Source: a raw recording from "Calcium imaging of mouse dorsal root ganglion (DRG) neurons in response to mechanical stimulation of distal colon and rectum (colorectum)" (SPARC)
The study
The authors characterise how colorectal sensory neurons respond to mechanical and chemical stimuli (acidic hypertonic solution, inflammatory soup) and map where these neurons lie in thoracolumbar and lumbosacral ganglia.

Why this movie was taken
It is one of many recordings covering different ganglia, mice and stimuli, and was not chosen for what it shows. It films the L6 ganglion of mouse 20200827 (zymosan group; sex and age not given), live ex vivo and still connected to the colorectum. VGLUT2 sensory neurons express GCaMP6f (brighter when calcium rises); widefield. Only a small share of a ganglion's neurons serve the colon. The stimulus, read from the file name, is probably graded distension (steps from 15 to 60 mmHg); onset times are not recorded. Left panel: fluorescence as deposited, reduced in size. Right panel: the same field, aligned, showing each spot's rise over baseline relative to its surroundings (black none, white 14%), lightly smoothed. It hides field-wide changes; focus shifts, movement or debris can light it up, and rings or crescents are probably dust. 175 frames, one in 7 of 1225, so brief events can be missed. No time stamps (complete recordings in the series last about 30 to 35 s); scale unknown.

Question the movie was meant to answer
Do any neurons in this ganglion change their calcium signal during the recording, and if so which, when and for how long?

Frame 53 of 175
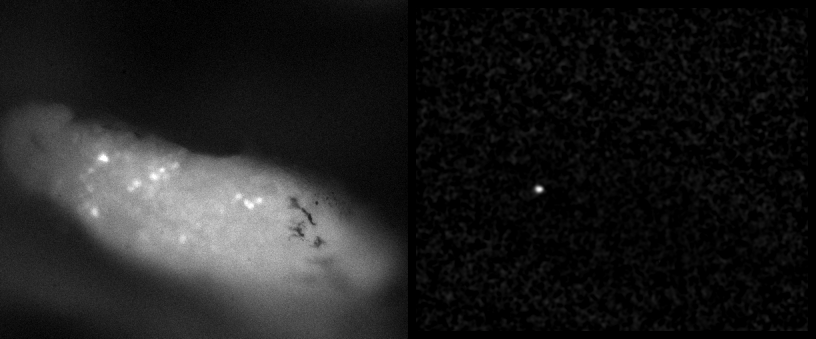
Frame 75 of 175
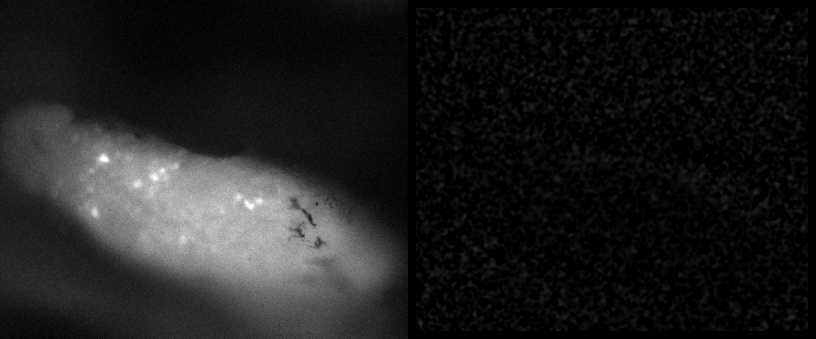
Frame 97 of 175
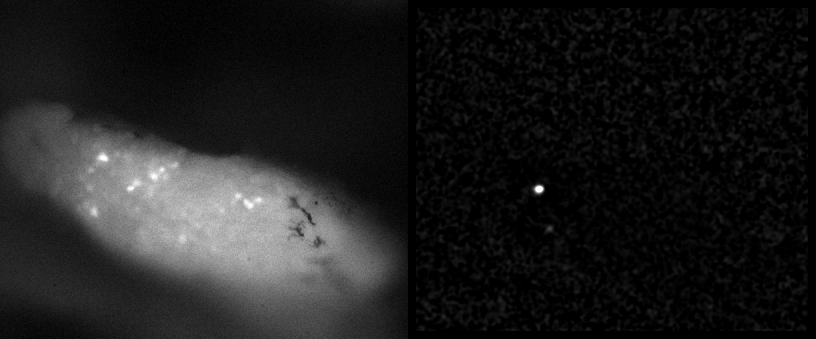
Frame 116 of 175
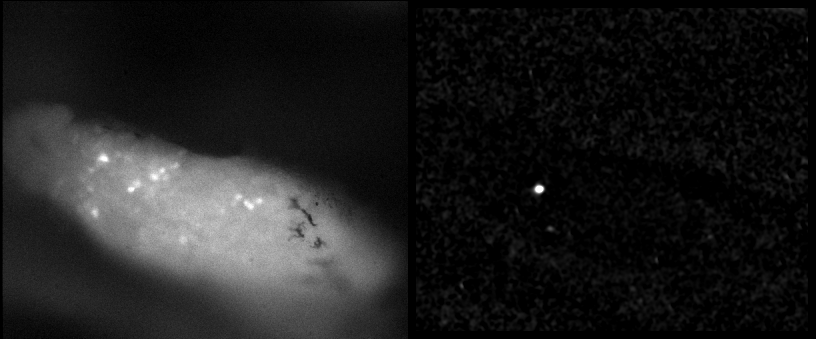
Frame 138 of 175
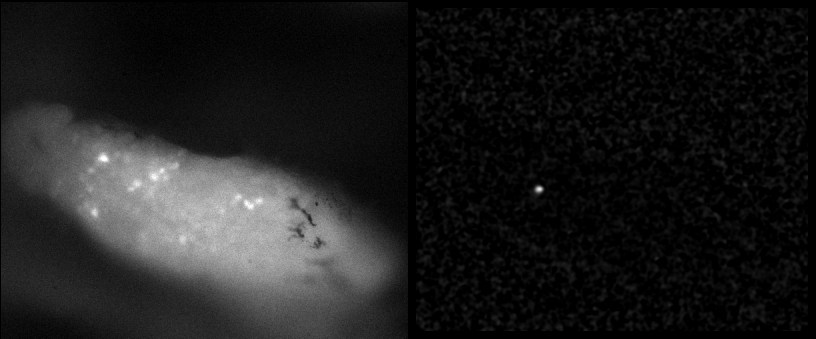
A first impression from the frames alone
Recruitment delay does not shorten with presumed step strength: prompt, late, then prompt. The soma rises at about frame 45, 89 and 107. If steps follow the roughly 33-frame timing of a labelled recording in the series (starts near 41, 74 and 107), the neuron answered the second and fourth steps at once but the third only about 15 frames late. A plain stretch threshold predicts shorter delays at higher pressure. Possible causes are fatigue of the ending after the first burst, wall relaxation or contraction that changed local strain, or spontaneous firing that overlapped the step. The step times are inferred, not recorded.

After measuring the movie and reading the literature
Late nerve-cell response follows a late tissue movement
In one recording, a colon-sensing nerve cell answered the third presumed pressure step late, but the ganglion's own movement, which normally marks the bowel filling, was late by about the same amount, so the cell may simply have answered a stretch that arrived late.

Whether the stretch itself was late cannot be tested directly: neither pressure nor colon diameter was recorded. What follows rests on one late step, one clear neuron and ganglion movement as a stand-in.

A neuron with its ending in the colon wall reports what the wall does. The first reader saw one L6 soma rise three times and, with borrowed step times, judged it prompt, late, then prompt. That is in the pixels: surround-corrected fluorescence climbs 27, 33 and 37 percent over noise near 1.3 percent, rising at frames 44, 88 and 105. None of 300 random tissue spots approaches this, so it is not a movement artefact.

The borrowed schedule also largely holds. Filling the colon tugs on the ganglion, and in 4 of 4 usable sister recordings the third tug begins at frame 73. In the main movie it does not. Movement along the step-four direction stays flat (0.09-0.12) from frame 74 to 86, rises to 0.50 and 0.73 from frame 89, and falls to 0.27 at the usual release. The soma starts at frame 88. In the sister recording the tug was on time, and so was the same soma, identified by a matching 2-pixel offset of the whole field. Across 7 of 7 responses of this soma, the rise lies within three frames of movement.

Several measurements cut the other way. The late movement is only about 3.5 SD above quiet frames, one quiet position scores as high, and unsigned change size does not separate it. At step one a weak movement drew no response, at step two a similarly weak one did, and at step four the soma led the movement estimate by three frames. A secondary change point lies at frame 76, though not in the distension direction. A stretch too small to tug the ganglion at frame 73 remains possible. A second cell joins late and passes a random-spot test over two epochs (0 of 300), but its onset is vague and it is silent in the sister trial.

On balance, late effective stretch is likely (about 70 percent). A truly late ending or fatigue is weaker: the sister trial shows sustained earlier firing without delay, and step four was answered at once. Why stretch came late is unknown: slow inflow, a valve or leak, or muscle tone that yielded.

The source paper gives the 5-second steps and treats movement as something to correct; the passages read do not report delay. Bladder work already links afferent firing to wall distortion, so this is one more instance, not a new principle. The practical point is that nominal step times alone are unsafe for scoring latency.

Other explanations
1. Stretch came on time but was too small to move the ganglion, and the neuron or ending was truly late (about 15%, including fatigue). For: step-2 movement was faint yet evoked +27%. Against: step-2 movement was still detectable as a level change (0.06 to 0.22), while frames 74-86 stay flat; step 4 is answered at once after a shorter gap; the sister trial shows sustained earlier firing and no delay; the weak second cell was late without firing in step 2.
2. Wall tone or contraction resisted filling, then yielded at about frame 87. This is one possible cause inside the 70% (about 20 of those points). For: uneven movement within the step. Against: same direction as passive distension and partly cancels at release; no direct evidence of muscle activity.
3. Spontaneous firing overlapping the step (about 8%). Against: coincides with movement, decays from the nominal release.
4. Movement or focus artefact in the soma trace (under 2%). Of 300 random spots, none reaches the soma's change (soma +17.3% at frames 89-98, null max 4.6%); seven steadily bright somata change by -1.7 to +1.2%.
5. Timing slip in the file (about 5%). Against: several other boundaries, including release at 99, are on schedule.

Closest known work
Nearest, PMC9602904 (passages opened): mouse bladder afferent activity follows the rate of wall distortion and transient contractions evoke bursts. Same principle, that firing follows wall deformation; different organ and whole-nerve recording. What is left as new is only one event in one colorectal soma, with ganglion movement used as the timing mark.
PMC7991386 (opened): same preparation and steps; reports classes and movement, not delays or movement used as a clock.
PMC6513768 (passages opened): same lab, same four 5-s steps and classes in lumbosacral ganglia; no delay in the returned passages.
PMC3791392 (passages opened): mouse rectal spinal afferent endings respond to stretch with muscle paralysed; no graded pressure.
PMC5739434 (passages opened): rat bladder afferents fire with transient pressure rises; different organ and species.

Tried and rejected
Whole-frame cross-correlation flips by about 0.5 px between tissue and fixed dust, so I used gradient-based deformation and tissue-minus-background shift. The two recordings of this ganglion are not simultaneous: movement correlations -0.09 and 0.23, responses differ; trial order unknown. L5 background tracking hit its 10 px limit and was left out. Leaving out any one movement measure keeps frame 73 near zero (-0.05 to 0.02) and frame 87 at 0.27-0.35. The injected-step check in a check recovers its input by arithmetic, so it is not evidence of sensitivity; the quiet-frame SD (0.10) is. The bootstrap interval collapsed to one frame and is not used. The second cell shows no clear response in the sister recording (a check plot). Its automatic onsets disagree (frames 84 and 93), so it supports but does not establish a shared delay.
Could processing have produced it? The soma timing comes from the left panel without temporal smoothing; keeping one frame in 7 limits precision to about one frame and could hide brief events. Movement is measured in the reduced left panel, which may already have been aligned before deposit, so absolute tissue shift is unreliable; the six-measure projection weights were chosen from large step movements, but four different templates agree (2.8-3.7 SD at frames 87-89).

